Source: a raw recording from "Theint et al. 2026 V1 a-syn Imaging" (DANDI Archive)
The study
The authors inject primary visual cortex (V1) of Thy1-jRGECO1a mice with alpha-synuclein pre-formed fibrils, which seed aggregates in neurons, or with a control solution, and image the awake mice through a cranial window over the following months, as a model of Lewy body dementia.

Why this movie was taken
It is one of many recordings made to measure spontaneous and visually evoked activity. This one is spontaneous: an awake, head-fixed mouse before a black screen, 6 months after injection; fibrils or control is not stated. Two-photon imaging of upper-layer V1; depth is not given. Left: jRGECO1a fluorescence, brighter when neurons and their processes fire; it does not report aggregates. Right: same field, rise above each pixel's 30th percentile in the clip, black 0% to white +60%, smoothed; faint flickering grain is photon noise. Excerpt of raw frames 1296-1895 of 3000, recorded at 10 Hz, 4 averaged per frame (0.4 s each), 0 to 59.6 s from clip start. Pixels are 1.1 µm. Rigidly aligned; motion in depth remains; bleaching not corrected; may be rotated or mirrored.

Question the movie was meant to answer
How much spontaneous activity do V1 neurons and their processes show in this field, where and when?

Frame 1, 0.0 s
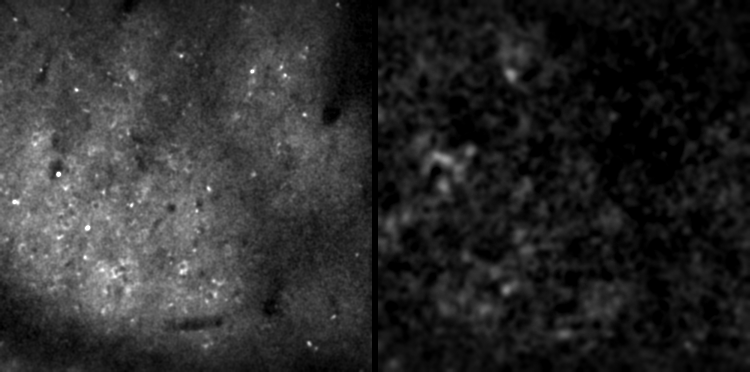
Neurons in upper-layer V1 of an awake mouse are mostly quiet at this moment, with activity confined to a few local patches. Thy1 drives jRGECO1a mainly in excitatory pyramidal neurons. When these cells spike, voltage-gated channels admit calcium, which binds the sensor and brightens it within tens of milliseconds. The signal fades quickly as calcium is pumped out: in other Thy1-jRGECO1a mice it halves in about 110-180 ms in V1 neurons (PMC6181368). Synaptic input can also raise calcium in dendrites and spines.

The labelled tissue is a dense mesh of dendrites and axons studded with small ring-shaped somata, their nuclei free of sensor, so the haze pools many processes. Unlabelled blood vessels probably make the larger dark round and elongated gaps. The brightest steady puncta show little matching rise, so they are probably sensor accumulated in lysosomes, as described for jRGECO1a in other work (PMC4846379), rather than firing cells.

With only a black screen in view, the recording probes activity generated by recurrent circuits and brain state. Fibril-seeded synuclein could alter it, but this animal's treatment is unstated. The clearest rise is an irregular, branched patch beside a vessel-like gap, perhaps active dendrites or adjoining somata. Smaller spots are raised elsewhere, while most neuropil shows only a weak rise.

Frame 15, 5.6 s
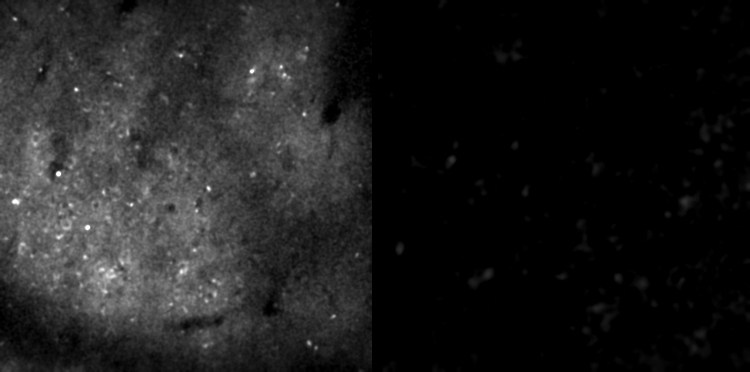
Spontaneous firing here is sparse and staggered: single compact sites light up one after another. A cell high in the field peaks at 0.4 s; one low in the field, weakly raised at the start, peaks at 1.2 s and has nearly faded by 2 s. Another flashes beside the elongated vessel at 3.2 s and is fading at 3.6 s, and two more, far apart, are bright at 4.4 and 4.8 s. The one at the edge has nearly gone by 5.2 s. Rise and fall within about a second fits a brief burst of spikes followed by calcium clearance. Their size, and a ring-like outline at the edge site, suggest small somata with sensor excluded from the nucleus.

The neuropil also rises weakly and diffusely, most in the lower field, at 2.4 to 2.8 s, probably pooled dendritic and axonal input. It dips field-wide at 3.6 s, partly recovers, and falls almost everywhere by 5.6 s. Cell outlines and steady puncta keep their contrast through this last fall, so a shared lull in activity explains it better than tissue movement. In other V1 recordings, neuropil activity is coherent over at least 200 µm (PMC5519560). The earlier branched patch vanished within 0.8 s, as brief activity could.

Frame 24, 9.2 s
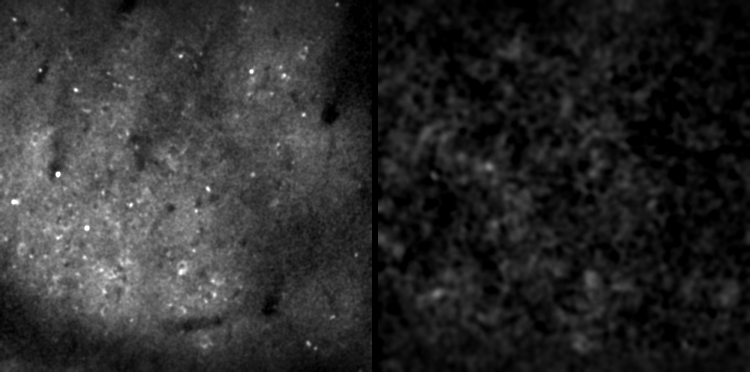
Individual neurons keep firing at staggered times, and by the end the neuropil around them becomes more active too. A site high in the field, with a diffuse halo, is raised from 6.4 to 6.8 s and fades by 7.2 s; without a crisp outline it may be a slightly out-of-focus soma with nearby dendrites. A compact round cell beside a vessel-like gap goes from a weak rise at 6.8 s to a strong peak at 7.2 s, is only faint at 7.6 s, and keeps a weak rise at 8.0 s. The sharp peak fits a short spike burst cleared within one sample, with a few later spikes perhaps sustaining the remnant.

At 8.4 and 8.8 s the ring-like edge cell active before 5.6 s lights up strongly again, so some neurons fire repeatedly within seconds. Neuropil, low from 6.0 to 8.4 s, rises in the lower field at 8.8 s, and by 9.2 s the weak rise spans most of the field, probably pooled synaptic and axonal activity. The edge cell has gone by 9.2 s; a 0.4 s loss is two to three half-decays of this sensor in other Thy1-jRGECO1a mice, so calcium clearance is enough to explain it.

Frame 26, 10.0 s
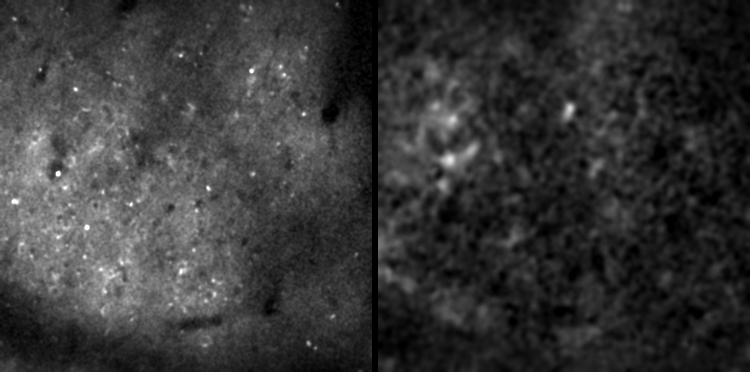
Neuropil across the whole field becomes more active, reaching its strongest level so far at 10.0 s, about 7% above its usual brightness. This is a coherent population event, probably pooled synaptic and axonal activity, with local hot spots standing out on it. A compact site in the upper middle of the field is not clearly raised at 9.2 s, weakly raised at 9.6 s and bright by 10.0 s, probably a spike burst in a small soma or a stretch of dendrite.

Around the vessel-like gap on one side, the neuropil turns by 10.0 s into a branched cluster of spots and short segments, including a ring-shaped soma at the gap's rim. Neighbouring cells and dendrites sharing input could do this. The gap looks darker mainly because labelled tissue around it has brightened while the unlabelled vessel has not. The steady punctum at its rim and the cell outlines nearby are unchanged, so a shift in depth is an unlikely cause. The cluster stands out from the rise elsewhere, so recruitment is uneven although the whole mesh takes part.

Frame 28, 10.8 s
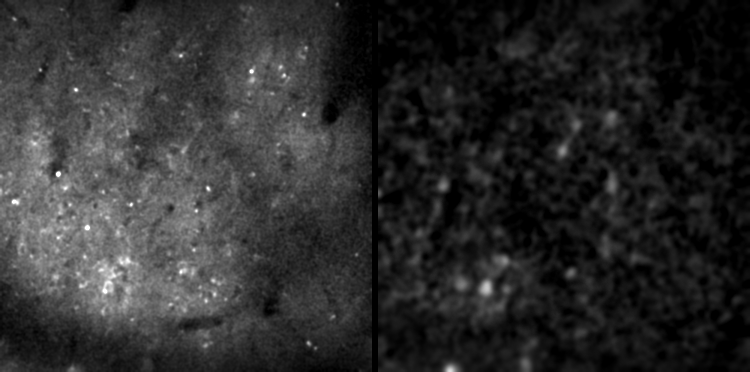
The population event holds through 10.4 s and then subsides, while a small group of cells or processes low in the field becomes brighter. The mesh is as raised at 10.4 s as at 10.0 s, then loses nearly half of that rise by 10.8 s. At 10.4 s two well-separated sites are strongest: one in the upper middle, farther across than the first, and one just below the punctum at the vessel-like gap. Both are weak by 10.8 s, as expected from brief bursts. Several neighbouring spots low in the field then rise together, the strongest over a ring-shaped soma with a dark centre; shared local input could explain this. A site at the lower margin, a different cell from the repeatedly active edge ring, starts rising at 10.4 s and is brighter at 10.8 s.

The first upper-middle site has gone by 10.4 s. Calcium in Thy1-jRGECO1a neurons clears fast enough for a brief burst to end within one sample, so that reading stands. A thin segment with two swellings appears below it at 10.8 s, perhaps a dendrite. The branched cluster changes its members at 10.4 s and has largely faded by 10.8 s.

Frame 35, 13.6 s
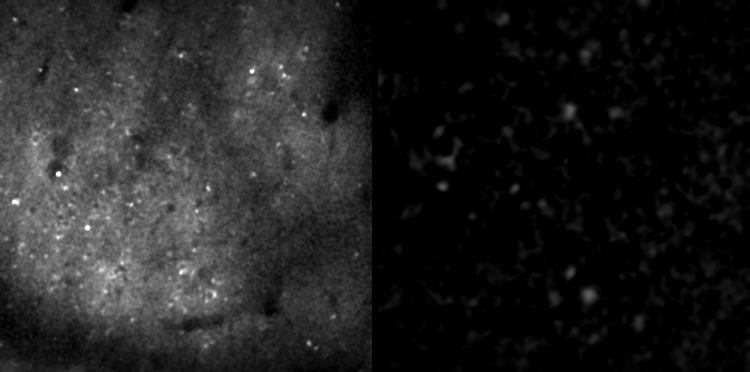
Individual neurons and short processes keep taking turns firing, against neuropil activity that twice drops away. The two-swelling segment brightens at 11.2 s, is fading at 11.6 s and is nearly gone by 12.0 s. That roughly one-second course makes a calcium event in a dendrite, or in two close neighbours, likely. In the lower group, the peak passes from the ring-shaped soma to an adjacent elongated site at 11.2 s, then another site flashes at 11.6 s.

Neuropil declines stepwise to near baseline by 12.0 s, is weakly raised across the field at 12.8 s, then falls again by 13.6 s. At 13.2 s several separated sites are bright together, a loose, brief co-activation. Two are clearest: a spot just below the punctum at the vessel-like gap, and a crescent-shaped soma low in the field, which is weak at 12.8 s, peaks at 13.2 s and is still raised at 13.6 s, as expected for a spike burst. The field-wide drops are probably network lulls: outlines, the gap and the steady puncta look the same at 13.6 s as before, so movement in depth is not needed.

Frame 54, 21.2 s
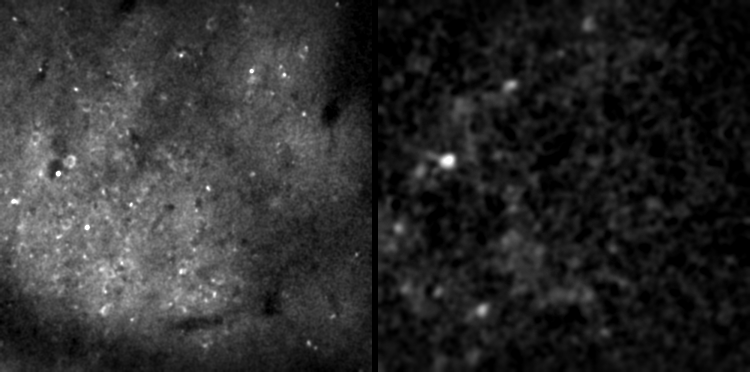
Individual neurons keep lighting up in turn while the neuropil rises, falls silent and rises again. It is raised at 14.4 s, low at 15.2 s, and raised from 15.6 to 16.8 s; two adjoining compact sites, probably neighbouring somata, brighten together at 16.0 s. By 17.2 s the mesh has dropped to its lowest level so far, in a single step, and it stays low to 19.2 s. Yet a ring-shaped soma on the side fires at 19.2 s, and two well-separated cells are bright from 19.6 s, one staying raised to 20.8 s, so firing does not require a strong field-wide rise. At 21.2 s the mesh is raised again, and a ring-shaped soma beside the round vessel-like gap, bright since 20.8 s, gives the strongest signal, probably a spike burst, with sensor excluded from its nucleus.

A cell above the elongated vessel is raised at 14.8 s, 17.6 to 18.0 s and 20.0 to 20.8 s, in both dim and brighter mesh, and overlaps at 20.8 s with a ring high in the field. These two are probably independent neurons firing repeatedly. Fine structure and steady puncta persist through the 17.2 s low, so it is probably a true lull.

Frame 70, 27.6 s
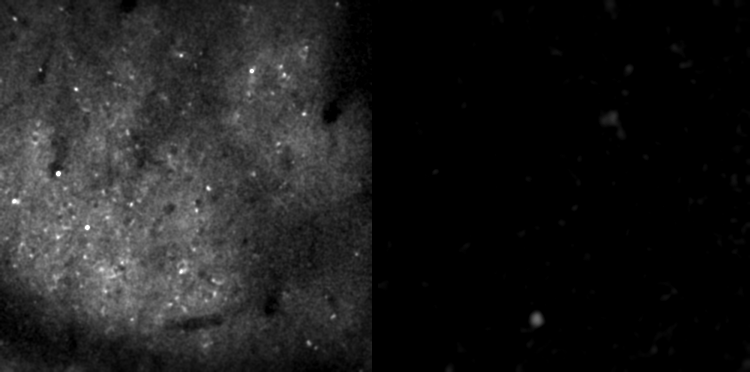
Individual neurons keep firing in turn, and the network then quiets gradually. The ring-shaped soma beside the round gap is no longer raised by 22.4 s. Another ring-shaped cell low in the field gives the strongest event, bright from 21.6 to 22.8 s; since the sensor's signal halves in 110-180 ms in other Thy1-jRGECO1a V1 neurons (PMC6181368), it was probably spiking throughout. An edge cell follows at 24.0 to 24.4 s, and at 24.8 s three somata brighten together, two of them neighbours low in the field. A compact site in the middle of the field is raised at 23.2 to 23.6 s and again at 26.0 to 26.4 s but not strongly between, probably one soma bursting twice. At 23.2 s several low sites and their neuropil are raised while the upper mesh stays quiet, perhaps shared local input.

The neuropil is strongest at 22.0 s, dips, and is strong again at 25.6 s. It then declines over about two seconds to near silence at 27.6 s. Outlines and steady puncta hold, so this is probably a network lull falling below the reference level, which itself includes ordinary background activity. One compact site near the elongated vessel and a faint irregular patch still rise, and either could be active.

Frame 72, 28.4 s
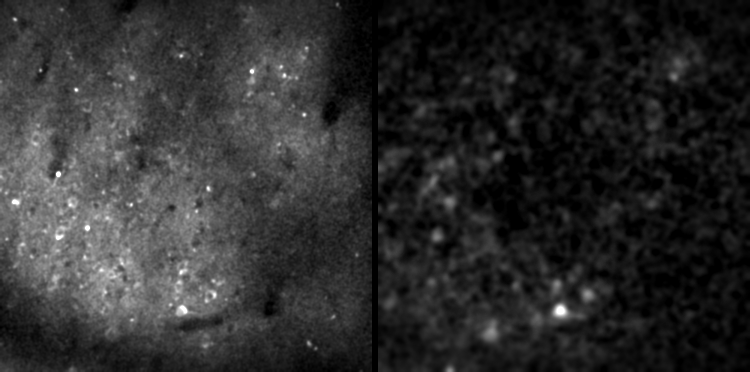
Neuropil activity returns to its usual weak, patchy rise by 28.0 s, and then a few small neurons light up within it. The quick rebound after the two-second decline to 27.6 s fits a brief network lull ending as input resumes. The compact site near the elongated vessel disappears by 28.0 s, as a weak, brief calcium rise would.

At 28.4 s a different, neighbouring soma at the vessel's end becomes the strongest signal, having been inconspicuous at 28.0 s. Its bright, filled body stands out far above the surrounding mesh, as a spike burst would produce; persistence over the next samples would mean that firing continues. A ring-shaped cell nearby and several cells farther up the field also rise, more weakly. Fine structure around them is no sharper than before, so these modest rises are better read as several neurons weakly active together, perhaps sharing input as the neuropil recovers, than as somata returning to focus.

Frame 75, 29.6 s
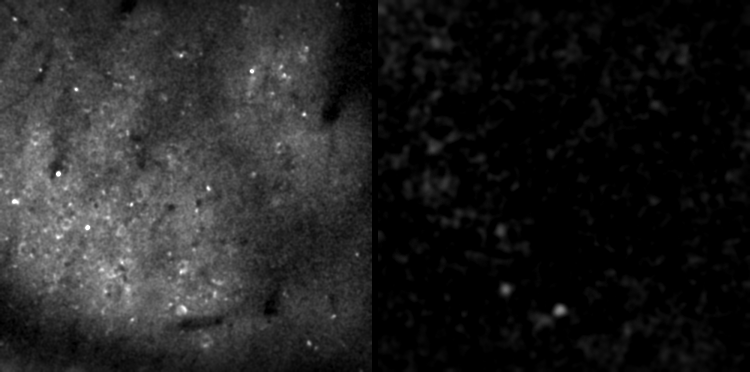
The soma at the end of the elongated vessel is winding down after its burst. Its signal falls stepwise from 28.4 s through 28.8 and 29.2 s, yet remains clearly raised at 29.6 s. A decay over more than a second is much longer than the 110-180 ms in which the sensor's signal halves in other Thy1-jRGECO1a V1 neurons (PMC6181368), so it probably kept spiking at a falling rate, or had a large calcium load to clear.

Other cells behave differently. A soma below the vessel flashes only at 28.8 s; a site across the field is raised at 28.8 and 29.2 s and almost gone by 29.6 s. A compact site in the lower field stays modestly raised from 28.8 to 29.6 s while the mesh around it darkens, perhaps weak continued firing.

The neuropil drops sharply at 29.2 s and further by 29.6 s. Cell outlines and steady puncta keep their contrast, so reduced synaptic and axonal activity is the likelier cause. The soma's tail continues through this drop, which shows that single-cell firing can outlast the population signal.

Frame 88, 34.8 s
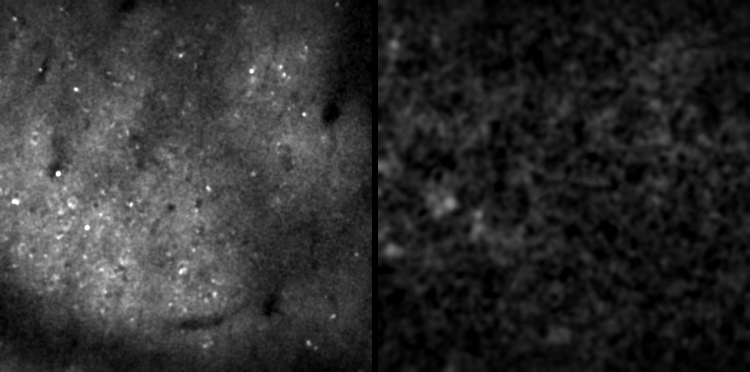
The neuropil swings between raised and nearly silent, and different neurons fire along the way. The mesh is weakly raised at 30.4 s, almost silent at 31.2 s, partly recovered by 32.0 s, low again at 32.4 s and raised across the field by 34.0 and 34.8 s. Because outlines and steady puncta hold their contrast, these are probably shared changes in synaptic and axonal activity.

The soma at the end of the elongated vessel is inconspicuous at 30.4 s, faint at 31.2 and 31.6 s, lost at 32.0 s, and builds from 32.8 s to a strong peak at 33.2 s, nearly gone by 33.6 s. It fired in raised mesh at 28.4 s and fires in dimmer mesh here, so its bursts do not depend on the population signal.

A ring-shaped soma below the round gap is raised at 30.4, 34.0 and 34.8 s, finally with a diffuse halo, perhaps active neighbouring dendrites. It follows the raised neuropil here, so it may share its input. A cell below the upper puncta peaks at 32.0 s and stays weakly raised through 34.0 s, despite the swings, a good candidate for sustained firing.

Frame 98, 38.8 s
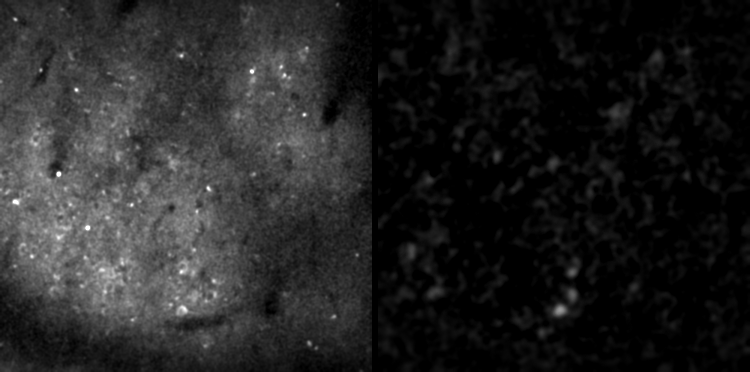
Several neurons fire within about two seconds as the whole neuropil becomes strongly active, so single cells and population rise together here. The mesh jumps at 36.4 s and, after easing at 36.8 s, peaks again at 37.6 s, about 7% above its usual brightness at 36.4 s. A compact mid-field cell is bright at 36.0 and 36.4 s and fading at 36.8 s. A second below it lights up at 36.4 s, peaks at 37.2 s and stays raised through 37.6 s. One site higher up, raised from 36.4 s, becomes a pair by 37.6 s, and the brighter half switches at 38.0 s. These are probably two adjoining somata firing slightly out of step.

The strongest event is a soma above the elongated vessel. It is inconspicuous at 36.8 s, fills with signal by 37.6 s, with thin processes leaving the body, and stays saturated at 38.0 s while the neuropil drops sharply, so it is probably still spiking. Only a weak rise remains at 38.8 s, as expected from calcium clearance.

By 38.8 s the mesh is quiet, and the soma at the vessel's end is raised again, probably a new burst.

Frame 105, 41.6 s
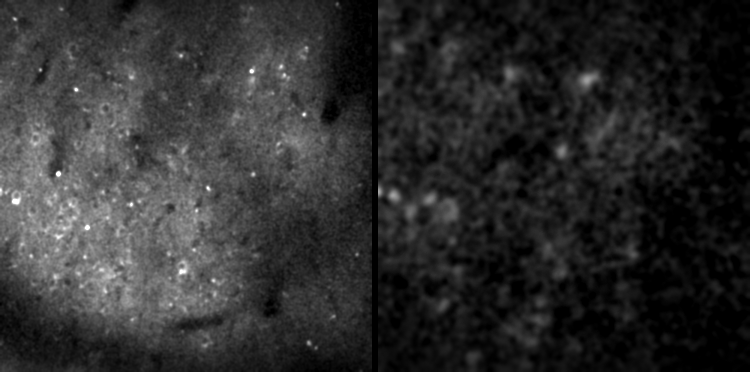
Individual neurons go on firing in turn, first in dim neuropil and then as the mesh recovers. The soma at the elongated vessel's end stays raised through 39.2 s, weakens at 39.6 s and is barely visible by 40.0 s, while the mesh stays dim, as expected when a burst ends. One site toward the side cluster flashes at 39.2 s, and a ring-shaped soma in that cluster is raised at 40.0 and 40.4 s. Another lower-field site rises at 39.6 s, weakens, recovers by 40.4 to 40.8 s and is nearly gone by 41.2 s, perhaps two short bursts.

Neuropil is raised again by 40.4 s and stays so to 41.6 s. A compact cell high in the field then peaks abruptly at 41.2 s and is only faint at 41.6 s, a probable brief burst, while a neighbour strengthens. The side cluster at 41.6 s is mixed: a ring-shaped soma has stayed raised since 41.2 s, probably firing, but at least one adjoining rise lies right beside a very bright steady punctum, where a slight sideways shift of the tissue could mimic activity.

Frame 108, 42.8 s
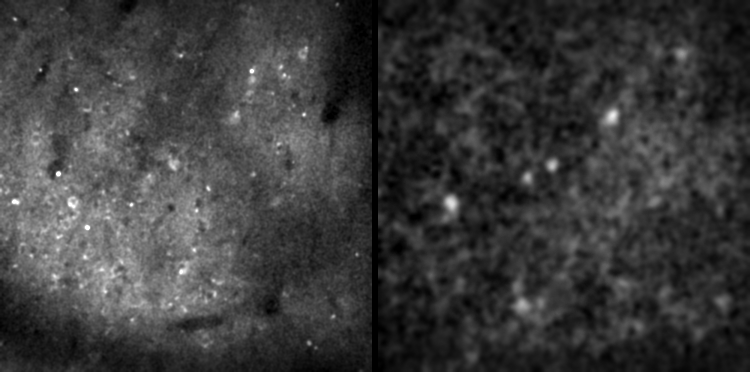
Three neurons build up calcium over successive samples while the neuropil climbs to its strongest level so far, making spike bursts likely. A filled cell body in the upper field, weakly raised at 42.0 s, is bright at 42.4 and 42.8 s. A mid-field cell appears at 42.4 s and strengthens by 42.8 s, joined by a close neighbour. In the side cluster, a ring-shaped soma is faint at 42.0 s, then climbs to its peak at 42.8 s; it lies beside the ring noted at 41.6 s. The adjoining spots were gone by 42.0 s, which brief calcium events could also do. Other sites flash for a single sample and remain ambiguous.

The neuropil eases at 42.0 s to about its usual level, rises first on the side away from that cluster at 42.4 s, by 7 to 10% there while the cluster side is unchanged, and spans the field by 42.8 s at about 9% above its usual brightness. Outlines and steady puncta keep or gain contrast, so input arriving at one side and then recruiting the rest explains this better than tilting tissue. With several somata peaking at the same time, this is a population event.

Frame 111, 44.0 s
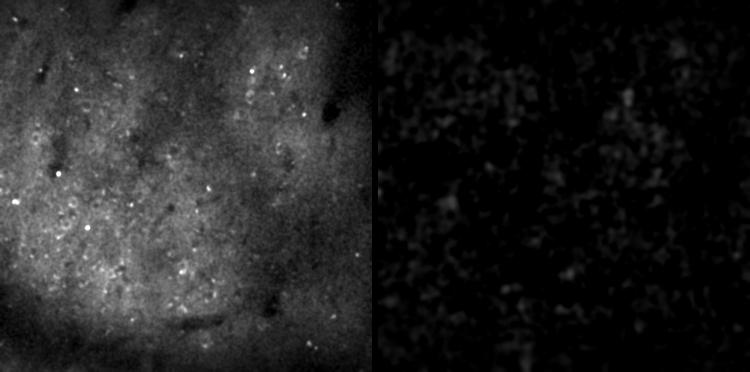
Neurons that fired at 42.8 s quieten, while a few others become active before the population event ends. The upper-field soma falls sharply by 43.2 s, but a weak rise persists at 43.6 s, and the side-cluster ring also drops by 43.2 s. The mid-field pair weakens strongly within 0.4 s, which suits a short burst given how fast Thy1-jRGECO1a signals clear.

A compact, probably small soma across the field turns on at 43.2 s, is weaker at 43.6 s and gone by 44.0 s, fitting a brief burst. Low in the field, a cell raised since 42.8 s peaks at 43.2 s. A thin oblique segment nearby, faint at 42.8 s, brightens only at 43.2 s, perhaps an active dendrite. At 43.6 s a short row of sites brightens beside the fading ring.

Neuropil stays strongly raised through 43.2 and 43.6 s, so the event lasts about a second, then drops close to silence by 44.0 s. Cell outlines and vessel-like gaps stay as they were. A shared end of synaptic and axonal firing, with fast clearance, is therefore the likelier reason for this abrupt loss.

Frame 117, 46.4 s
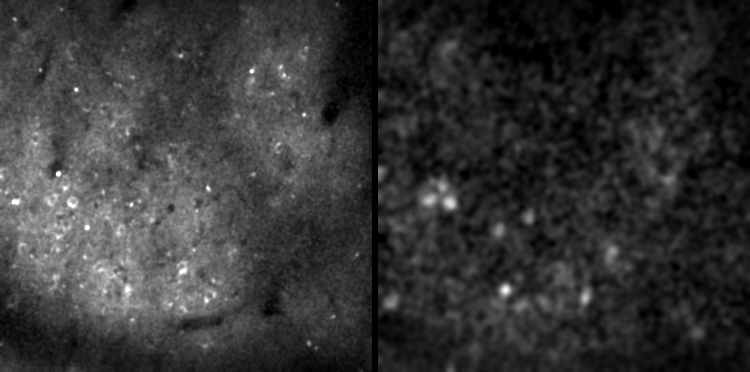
A neuron just above the elongated vessel gives a strong spike-burst candidate as the network signal recovers. It is undetectable at 44.8 s, then its ring-shaped soma brightens abruptly at 45.2 s and stands out less and less from its surroundings through 46.4 s. It stays visible while the surrounding neuropil changes from nearly silent to raised, so its own calcium entry explains it, probably with some continued spiking. Two neighbours low in the field follow briefly, one at 45.6 s and another at 46.0 s.

At 46.4 s, a third lower-field site becomes the strongest signal, and three adjoining sites brighten together on the side of the field, at least two of them ring-shaped somata. Only diffuse neuropil was raised there at 46.0 s. Shared local input probably recruited these neighbours: the tissue around them keeps the same outlines, so they stand out because they brightened. About ten separate sites are active at once across the field, the most so far.

The neuropil is quietest at 44.4 s, recovers unevenly from the upper field, and by 46.4 s is about 7% above its usual brightness everywhere. Cells and mesh peaking together point to a population event.

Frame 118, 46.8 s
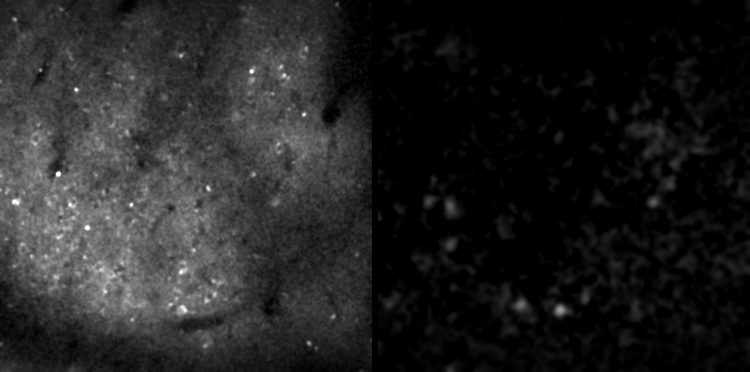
The population event ends: the neuropil signal collapses within 0.4 s, from about 7% above its usual brightness to 3% below. The surrounding outlines, vessel-like gaps and steady puncta stay in place with nearly the same contrast, so a network lull explains this better than tissue moving in depth. The speed is compatible with calcium clearance, since in other Thy1-jRGECO1a mice the signal halves in 110-180 ms (PMC6181368). The loss is uneven: mesh near the side cluster and high in the field goes almost silent, but mesh on the opposite side keeps a weak rise, as patchy input would leave.

The strongest lower-field site at 46.4 s vanishes, as a single short burst would. Two of the three cluster sites remain weakly raised and may hold residual calcium. The neuron above the vessel, now at the end of its decay, is only faint. Two other compact sites appear low in the field. The brighter, near the vessel's end, is the soma that has burst repeatedly; it was not raised at 46.4 s, so this is probably new firing that begins as the mesh falls quiet.

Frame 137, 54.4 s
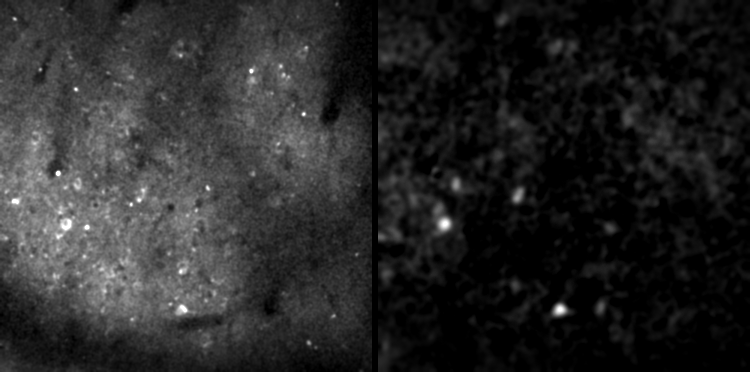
Two neurons give the strongest signals at 54.4 s, and both have been firing repeatedly. A ring-shaped soma low in the side cluster bursts at 49.6 s, is raised again from 51.2 to 52.0 s, is absent at 53.2 s and is brightest at 54.4 s, its sensor-filled cytoplasm standing out around a dark nucleus. The soma at the elongated vessel's end is raised at 46.8 and 47.6 s, strong at 49.2 s, lost at 50.4 s, strong again at 51.2 s, absent at 53.2 s, and strong once more at 54.0 and 54.4 s. It bursts in quiet mesh at 49.2 and 51.2 s and in raised mesh at 54.0 s, so its firing is largely independent of the population signal.

Neuropil is raised at 48.0 s, low from 48.4 to 50.0 s, raised at 50.4 s, nearly silent at 50.8 s, low at 53.2 s and patchily raised at 54.0 to 54.4 s. At 50.4 s several sites around the round vessel-like gap brighten, some of them ring-shaped somata at its rim. The darkened centre they surround is the unlabelled gap, so neighbours active together for one sample is a fair reading, though a slight shift at that edge may add to it.

